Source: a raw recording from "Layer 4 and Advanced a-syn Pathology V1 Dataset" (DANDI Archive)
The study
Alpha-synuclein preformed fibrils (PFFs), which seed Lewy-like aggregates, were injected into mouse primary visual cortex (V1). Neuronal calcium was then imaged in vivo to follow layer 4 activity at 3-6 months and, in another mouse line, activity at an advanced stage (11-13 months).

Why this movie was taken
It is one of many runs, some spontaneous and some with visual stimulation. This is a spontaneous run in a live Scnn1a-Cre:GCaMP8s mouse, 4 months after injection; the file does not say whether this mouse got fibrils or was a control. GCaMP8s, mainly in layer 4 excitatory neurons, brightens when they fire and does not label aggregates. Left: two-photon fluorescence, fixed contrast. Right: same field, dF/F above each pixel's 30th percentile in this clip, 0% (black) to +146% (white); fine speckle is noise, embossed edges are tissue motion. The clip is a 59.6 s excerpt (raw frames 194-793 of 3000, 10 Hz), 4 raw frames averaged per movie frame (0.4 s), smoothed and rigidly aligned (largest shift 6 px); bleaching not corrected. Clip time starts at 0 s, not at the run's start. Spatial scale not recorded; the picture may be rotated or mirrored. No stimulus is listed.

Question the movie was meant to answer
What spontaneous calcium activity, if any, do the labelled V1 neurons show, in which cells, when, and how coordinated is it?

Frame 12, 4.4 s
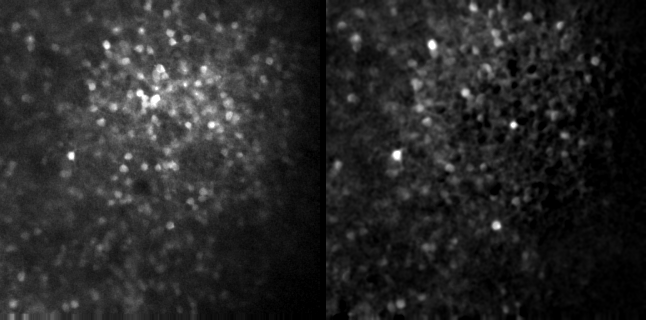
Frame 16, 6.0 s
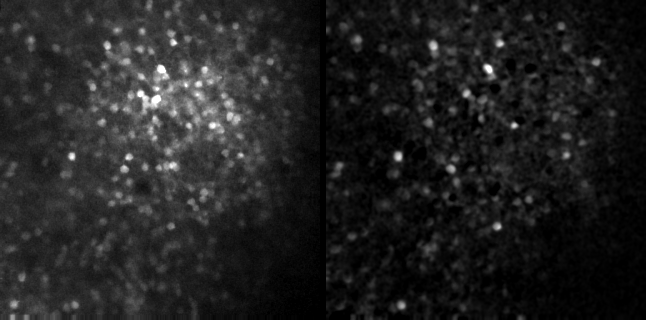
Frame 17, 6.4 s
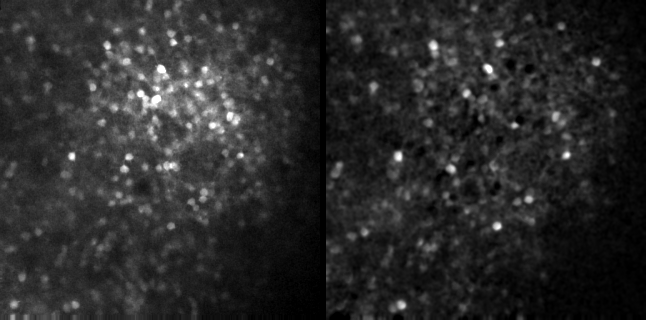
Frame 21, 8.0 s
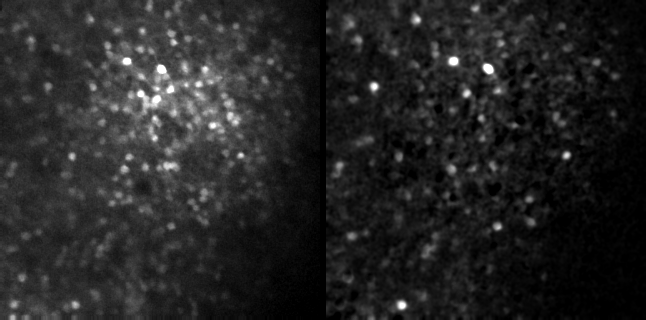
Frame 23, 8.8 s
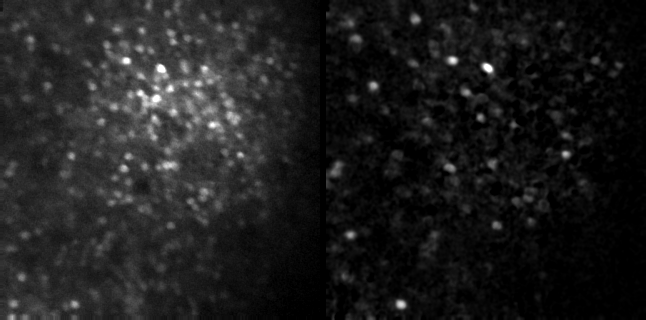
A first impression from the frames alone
Dark silhouettes mark neurons that later become among the most strongly active. Seen in frames: several dark spots lie where strong transients later occur. The dark spot just right of the upper cluster is the soma that is strong at 13.6-19.2 s. The upper-right one jumps at 20.0 s. The one at the cluster's upper edge, still dark at 13.6-20.8 s, reaches the top of the scale at 27.2 s. The one beside the small cell right of the cluster is the repeatedly active neuron, and one left of the cluster is raised around 47-56 s. The cluster soma is dark again at 28.8 s, between its active episodes. The notes call such cells probably silent but do not link them to later activity. Inference: they may be truly silent, or suppressed by inhibition, while their surroundings are active, and then fire in bursts. Two artefacts could mimic this: cells with high resting fluorescence take up proportionally little neuropil signal, and a baseline taken from a clip with later activity can sit too high.

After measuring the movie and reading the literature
Dark cells are quiet cells, not suppressed ones
In one clip 30 quiet nerve cells looked dark in the brightness-change map and 12 of them later fired strongly, but none of the 30 grew dimmer as its surroundings brightened, and much of the pattern can come from how the map sets its zero.

This clip shows GCaMP8s in mouse V1 during spontaneous activity. The first reader noticed dark, soma-sized holes in the dF/F map and saw that several later became strongly active neurons.

The holes are visible. Of five named cells outside the cluster, four later reach 129-144% dF/F and one only 63%; the cluster soma said to be dark at 28.8 s was not confirmed. Among 286 cells, 30 quiet silhouettes appear in the first 8 s and 12 later exceed 60%, against 20 of 121 other quiet cells. So dark cells are enriched for later activity, but most do not become strong, and matched pairs do not differ significantly.

Two things stand against my explanation. A run-wide baseline, the best test, could not be made because the neighbouring run shows another field. And a pure baseline effect should look much the same forwards and backwards in time. It does not: with equal windows in six movies, dark cells' excess of strong activity is 0.18 afterwards and 0.06 before, difference 0.12 (0.04-0.19). Decay of the indicator after a burst might cause this, but I have not tested it.

Suppression was tested directly. In all 30 silhouettes the soma rises and falls with its surround (minimum r 0.60), although shared tissue motion helps that agreement. In 171 cells from six movies, neuropil-corrected fluorescence 2-6 s before the first isolated strong event is 1.6% above, not below, the cell's other quiet periods; an artificial 5% dip would have been found. The dark cells' early floor is about 8-10% below their later one, but they were selected for being low, and dark cells that never become strong show the same.

Processing could have produced much of the pattern. Zero is each pixel's 30th percentile in a one-minute excerpt, while neuropil falls through it. A cell bursting late therefore has its zero frames early, against a still-bright surround. Sliding each cell's activity to a random time over an unchanged surround recreates the excess in the main clip: 0.19 (0.07-0.30) against 0.21 observed. It does not explain everything: in run 9094 the forward effect exceeds this null, and 17 of 35 silhouettes survive a 5th-percentile baseline. Those are plainly quiet cells in an active surround.

The association appears in all six movies, including gratings runs. Treatment is unknown. The nearest paper opened, PMC7815594, covers baseline bias and missed inhibition; only a methods caution is left as new. Verdict: observation partly confirmed; suppression not supported; weak prediction of coming activity by quietness is not excluded.

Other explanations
1. Suppression before a burst (about 4%). For: corrected early floor of dark, later-strong cells is 0.90 of the later floor, against 1.09 in other cells (c=0.7, n=14), and 0.92 against null 0.96 [0.92-1.00], just below it; also 0.94 against [0.94-1.00] at c=0.5. Dark cells drop below their own p5 in 11.4% of early frames against 1.5% in others. Against: silhouettes are selected for low early values; dark cells not later strong show the same 0.91; no pre-burst dip in 171 cells with 5% detectable; 0/30 anticorrelated. A small minority could be hidden in the median.

2. Quietness genuinely predicts coming activity, without suppression (about 12%). For: forward excess larger than backward, pooled, strongest in 9298 and 9094. Against: after-minus-before interval includes zero in 5 of 6 movies separately; shift null gives forward bias in main; weak correlations in main. Not excluded.

3. High resting fluorescence dilutes neuropil. Contributor: three named cells have contrast 1.9-3.5, but rho is 0.17 and dark cells with contrast near 1.0-1.4 exist.

4. Motion or focus. Shared dips near 2, 17 and 25 s; dark spots persist at fixed somata. Minor, but shared motion also raises soma-annulus correlation, which weakens that test.

5. Left-panel saturation: 16-24% of disc pixel-frames in three named cells. It flattens their peaks, not their dark periods.

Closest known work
Nearest: PMC7815594 (passages opened), Curse of Negativity: negative deviations below baseline occur in calcium data when tonically active cells are inhibited, and tonic firing raises the baseline. Same: a below-baseline soma depends on baseline and activity. Differs: it argues real inhibition is missed; here none is shown.

PMC5823956 (passages opened), FISSA: neuropil contaminates somata; subtraction can give negative signals; F0 as 5th percentile. Same ingredients, no silhouettes or later activity.

PMC8643497 (passages opened): alpha-synuclein seeding, cortical two-photon imaging, neuropil correction and a sliding 8th-percentile baseline. Closest biology; nothing on dark somata in passages read.

PMC5519560 (abstract only): V1 neuropil modulations are coherent and more reliable than somata.

Left as new: only the worked case that clip-percentile silhouettes are enriched for cells active elsewhere in the clip, a methods caution.

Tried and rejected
- My earlier claim of rough time symmetry (a check used unequal windows and raw rates) is withdrawn: equal windows show forward bias.
- A check multiplied 8-bit values without conversion, so its right-panel numbers and ROI centres were wrong; redone in a check. Two ROIs there were off target; the left cell was re-measured in a check.
- Same-field baseline from 9085 failed: different field.
- A baseline from frames 0-24 removes all cells above 10% (0/150), partly by construction; not used as proof.
- The 34-40 s baseline keeps the association (rho 0.27, partial 0.23): against a pure choice-of-percentile account.
- Dividing by the common annulus trend leaves 42 of 66 cells with gaps above 10 points: slow decline is only part of the cause.
- A sliding-window version in main gave observed 0.07, below null 0.16 [0.12-0.22], so the shift null is not an exact model.

